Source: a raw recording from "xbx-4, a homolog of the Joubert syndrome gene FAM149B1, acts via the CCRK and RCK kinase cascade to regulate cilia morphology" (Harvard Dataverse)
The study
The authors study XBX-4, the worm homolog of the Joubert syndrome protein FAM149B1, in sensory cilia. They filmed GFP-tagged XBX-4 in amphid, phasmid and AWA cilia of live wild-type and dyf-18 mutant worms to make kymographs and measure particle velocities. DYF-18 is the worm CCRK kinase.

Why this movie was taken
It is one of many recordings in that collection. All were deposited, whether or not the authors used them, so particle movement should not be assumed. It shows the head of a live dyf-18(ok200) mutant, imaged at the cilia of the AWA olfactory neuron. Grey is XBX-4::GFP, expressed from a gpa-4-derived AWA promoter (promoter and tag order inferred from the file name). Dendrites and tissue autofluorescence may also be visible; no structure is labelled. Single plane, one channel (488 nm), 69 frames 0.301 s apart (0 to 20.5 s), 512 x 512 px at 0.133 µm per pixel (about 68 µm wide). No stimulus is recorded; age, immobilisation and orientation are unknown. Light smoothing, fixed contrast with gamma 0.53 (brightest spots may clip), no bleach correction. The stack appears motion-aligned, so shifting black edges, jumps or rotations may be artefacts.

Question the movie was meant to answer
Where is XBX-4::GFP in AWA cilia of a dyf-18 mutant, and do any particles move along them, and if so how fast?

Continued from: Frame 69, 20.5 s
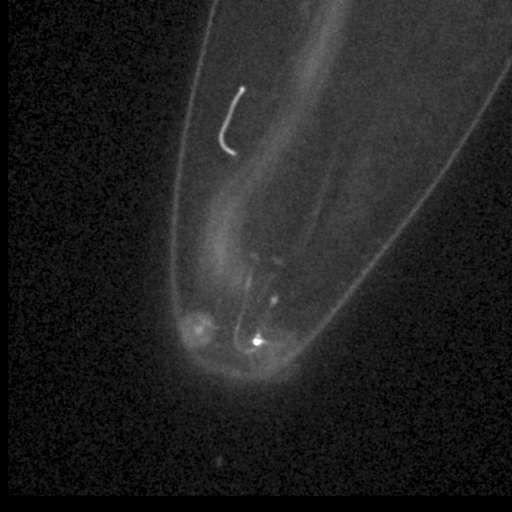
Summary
The AWA neuron detects odours through a cilium at the nose, normally built and maintained by IFT: kinesin-2 carries trains outward and dynein returns them. DYF-18/CCRK acts upstream of DYF-5/MAK, a pathway that limits AWA cilium length and promotes branching [PMC9391949]. Here XBX-4::GFP marks a thin, hooked process, probably that cilium, with a dim shaft, a somewhat stronger bend and an intense spot about 8 µm from the presumed base (0 s).

XBX-4 keeps this arrangement for 20.5 s, and no moving particle can be followed. The head meanwhile bends and tilts slightly, probably by muscle action, bringing different depths into focus. Bend and arc trade places twice: the bend dims to a minimum near 8.4 s as the arc toward the cuticle appears, is clear again at 11.5 s with the arc gone, is lost at 15.1 s with the arc at its clearest, and returns partly by 18.1 s and clearly by 19.9 s. The isolated segment further back dims by 11.5 s, then recovers its length and brightness by 15.1 s. These reversals argue against lasting XBX-4 loss or disassembly. The large jumps near 9.0, 11.2, 11.5, 13.9, 14.2 and 15.4 s are alignment artefacts.

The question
This movie answers it partly. XBX-4::GFP lies along the shaft and bend and most intensely in the spot, with weaker patches near the presumed base (0, 11.5 and 20.5 s). The direction of the cilium is uncertain: in other AWA recordings of this collection the base and stalk are among the brightest parts, and one dyf-18 cilium carries a bright spot on the base side of a similar hook, so the spot here may be proximal rather than a tip. Its clipped brightness could hide exchange.

No particle could be followed, so no velocity can be given. At typical wild-type speeds (0.5 to 1.2 µm/s), a strong train could have covered 10 to 25 µm, against a visible path of about 12 µm, and repeated trains adding a quarter to the shaft's brightness would have been detectable. Weak or out-of-focus trains remain possible. The absence should not be generalised to the mutant: two other dyf-18 recordings show faint XBX-4 particles moving outward along hooked AWA cilia at roughly 0.5 to 0.7 µm/s. Two wild-type recordings show branched cilia with a bright stalk and no clear track, and in wild-type AWA IFT is seen in the stalk and very rarely in thin branches [PMC11593760]. More animals are needed before attributing this pattern to loss of DYF-18.

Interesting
1. The isolated segment, about 10 µm long, has sharp ends when in focus and bends with the tissue (0, 15.1, 20.5 s). It could be a misplaced cilium or a detached ciliary fragment; an obliquely cut dendrite is an alternative. Confidence is low. Z-stacks with an AWA membrane marker and a transition-zone marker such as MKS-5 would distinguish these.

2. Several strands meet at the intense spot: the bend, the arc, a short stub and a thread toward the smaller spot (11.5, 15.1, 20.5 s). It could be a residual fork holding XBX-4, like the Y-shaped cilium in another dyf-18 recording, a stalk seen end-on, or a crossing with the partner cilium. Confidence that strands meet in projection is moderate; that they connect is low. Super-resolution z-stacks and mosaic single-AWA labelling could test continuity, and FRAP would test retention.

3. The deep line curves toward the strands behind the base region (13.6, 15.1 s). It may be an AWA dendrite containing some XBX-4, meaning the protein is not strictly ciliary. Confidence is low, since autofluorescence could contribute. A dendritic membrane marker and non-GFP siblings would test this.

